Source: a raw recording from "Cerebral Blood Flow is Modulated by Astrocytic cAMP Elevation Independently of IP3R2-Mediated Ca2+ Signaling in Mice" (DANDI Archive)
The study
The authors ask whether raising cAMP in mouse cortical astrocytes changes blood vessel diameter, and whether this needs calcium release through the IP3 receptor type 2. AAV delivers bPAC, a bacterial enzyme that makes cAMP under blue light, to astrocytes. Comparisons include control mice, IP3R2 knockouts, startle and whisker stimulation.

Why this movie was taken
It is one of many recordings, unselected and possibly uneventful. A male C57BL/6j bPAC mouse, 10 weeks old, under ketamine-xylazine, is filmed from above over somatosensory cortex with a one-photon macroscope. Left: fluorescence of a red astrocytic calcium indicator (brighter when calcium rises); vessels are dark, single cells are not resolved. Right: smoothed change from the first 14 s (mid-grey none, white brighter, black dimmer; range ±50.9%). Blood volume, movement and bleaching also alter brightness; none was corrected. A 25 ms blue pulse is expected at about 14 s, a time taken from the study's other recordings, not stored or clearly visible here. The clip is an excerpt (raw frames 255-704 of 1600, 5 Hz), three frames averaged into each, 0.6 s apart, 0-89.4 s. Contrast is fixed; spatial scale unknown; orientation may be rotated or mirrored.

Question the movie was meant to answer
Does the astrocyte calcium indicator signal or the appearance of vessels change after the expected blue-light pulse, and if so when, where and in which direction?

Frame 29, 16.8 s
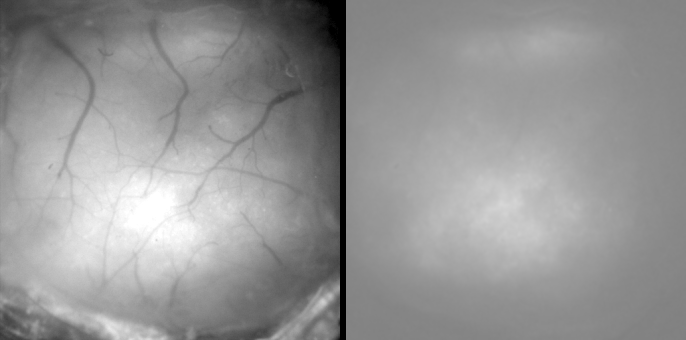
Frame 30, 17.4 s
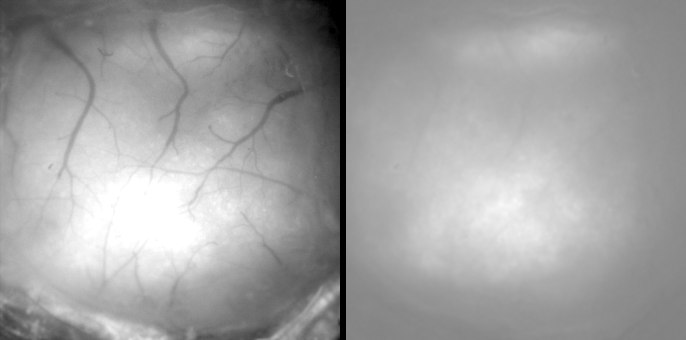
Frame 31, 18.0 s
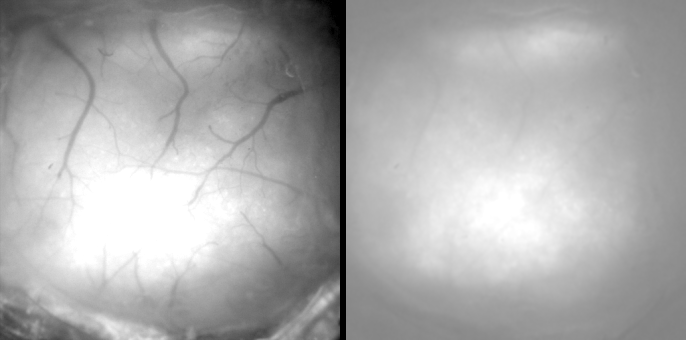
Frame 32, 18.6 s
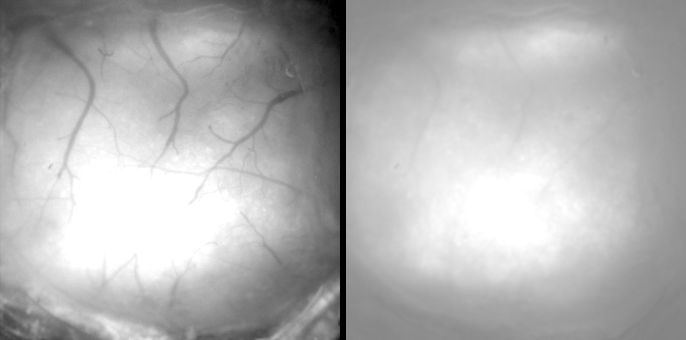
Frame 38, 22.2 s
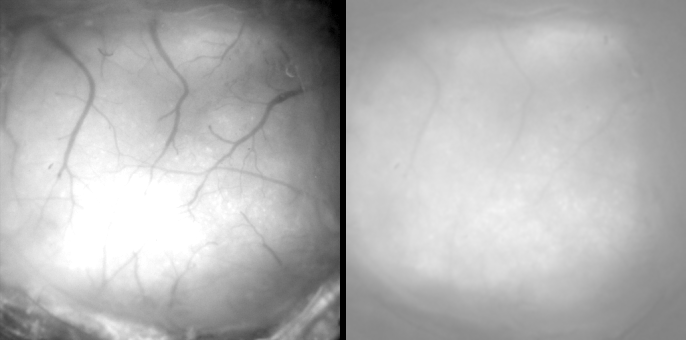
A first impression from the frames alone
Vessel lines look darker during the calcium fall than during the rise at similar tissue brightness. The trunk lines are barely visible in the change map at 16.8-17.4 s. They are distinct at 22.2-23.4 s and still traceable at 24.6-25.2 s, although the surrounding calcium signal is then similar or lower. The notes explain the lines by an indicator-free lumen brightening less than the tissue. That explanation alone predicts the same line contrast at the same tissue level on both limbs. Such a lag could mean a few seconds of added blood absorption or slight dilation too small to change trunk width, or endfeet and perivascular processes with different calcium kinetics. I compared the frames by eye only.

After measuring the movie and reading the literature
Vessel lines mostly track brightness, with tiny lag
When astrocytes brighten with calcium, the dark vessel lines stand out almost in step with the neighbouring tissue; in 5 of 10 vessel stretches they are slightly stronger on the fall than on the rise, by 0.2-0.5% of brightness, and this recording cannot say whether scattered light, blood or the cells beside the vessels causes it.

The test that would name the cause, blood-wavelength reflectance or vessel diameter imaging, cannot be run on this dataset. What follows is what is seen, then a guess.

Dark vessel lines appear in the change map when surrounding astrocytes brighten. The first reader noticed stronger lines while calcium fell than while it rose. Most of that is a matter of level. Early calcium is concentrated in a lower central area and an upper strip, away from the trunks. At frames 29-30 tissue beside the lateral trunk was up 11-18%; at frames 38-40 it was up 24-30%, and 3 of 3 trunks behaved alike. On 10 of 10 trunks in four bPAC movies, line depth followed local tissue nearly in proportion.

A small loop survives on 3 of 3 main trunks after matching to adjacent tissue: 0.17-0.21 percentage points, about a tenth of peak depth. No parallel line offset into tissue reached it, though the oblique trunk cleared its largest sham only narrowly. Three-frame averaging of a simulated single curve gives none, and an injected lag is recovered. Drift was at most 0.06 pixel.

The loop is not general. It is clear in 5 of 10 trunks and 2 of 4 bPAC movies. It is not separable from sham in rec_16130014, nor in the same mouse's rec_16130019, where calcium rose about half as much. Some vessel stretches show none or the reverse. Controls have no calcium rise and cannot test it.

The cause is untested. Widefield light over a vessel is gathered from a broad, partly deep volume, and light from beneath vessels remains substantial (Waters). The hot spot is brighter on the rise at matched local level in 4 of 4 bPAC movies, and vessel sections with a larger excess have larger loops within movies and within trunks. That leans towards light mixing. Against it, the strongest-looping trunk reverses the relation, the main central trunk shows none, dark off-vessel spots do not loop, and most of the lateral trunk's loop remains after broad light is included. Among the five looping trunks, broad light beats a 2-5 s lagged term in two, loses in two and ties in one. Extra blood absorption therefore remains open; width stayed within 0.7% during the fall on the main trunks, which does not exclude a small change. Perivascular astrocyte kinetics and imperfect flank matching also remain.

The source paper's text could not be found; the record reports nothing on this. Light spread and haemodynamic occlusion are both known. I rate this a real but tiny effect in some recordings, of undecided cause.

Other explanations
1. Delayed blood absorption or slight dilation (about 0.25). For: a term lagging calcium by 2-3 s removes the loop on 3 of 3 main trunks (0.02, -0.00, 0.02); with broad light in the same fit its sign still means darkening on 7 of 10 trunks; excitation is 560 nm, which haemoglobin absorbs. Against: it leaves 0.17 and 0.09 pp in rec_16130022; no width change seen on the fall; absent in the same mouse's other recording, although a proportional effect there would be only about 0.08 pp and hard to see. Test needed and not possible here: haemoglobin-wavelength reflectance or diameter imaging.
2. Perivascular astrocyte parts with faster calcium (about 0.15). For: loop confined to about 3 px from the centreline; a vessel lead of 0.01-0.06 s would describe it. Against: weak fits, cells not resolved.
3. Imperfect flank matching or apparent vessel shift (about 0.15). Red-blue dipoles flank the lateral trunk and the rec_16130022 left trunk, and flanks differ between rise and fall. Against: the central trunk loops with milder asymmetry; offset lines do not loop.
4. Processing. Three-frame averaging of a simulated single curve gives 0.00±0.04 pp; saturated pixels were masked in the maps. Unlikely.

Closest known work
Nearest, opened: PMC7647397 (Waters 2020; passages) simulates widefield cortex: light spreads over millimetres, and fluorescence under vessels is reduced but substantial. Same optics; differs in neuronal GCaMP and no rise/fall comparison.
PMC12119086 (passages opened): haemodynamic occlusion changes GFP brightness and tracks vessel size. Same confound; mainly two-photon, neuronal.
PMC10487464 (passages opened): Gq-driven astrocyte calcium without specific arteriole change; macroscope at 560/40 nm. Related set-up; no line-contrast loop.
PMC7758506 (search abstract only): heterogeneous astrocyte calcium near vessels; bears on rival 2.
Left as new: only the size of a rise/fall loop in vessel contrast under astrocyte calcium imaging, cause unassigned.

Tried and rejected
Coarse flanks in large boxes gave loops of 0.2-0.5 pp at half peak in the right panel, odd positive depths on the oblique trunk in the left panel, and reversed loops in rec_16130022's lower stretches; that script failed on controls, which have no peak. Replaced by straightened profiles with adjacent flanks. A pure time-lead model helped little.
Added on review: offset sham lines on every trunk; simulation of three-frame averaging (0.00±0.04 pp; noise included, 8-bit rounding not simulated); positive control, in which an injected lagged 0.3 pp darkening raised the measured loop by 0.17-0.18 pp on 10 of 10 trunks; joint broad-light and lag fits; within-movie and within-trunk permutation; off-vessel dark spots.
Corrected: rec_16130014 was called a weak repeat and is now not distinguished from sham; width stability was overstated as under 1% for the whole movie; 'artefact' was too strong because the cause is untested.
The smoothing in the right panel has an unstated width; it mixes vessel with flank and would dilute a loop rather than create one (inference). The excerpt keeps the baseline and the whole rise and fall.

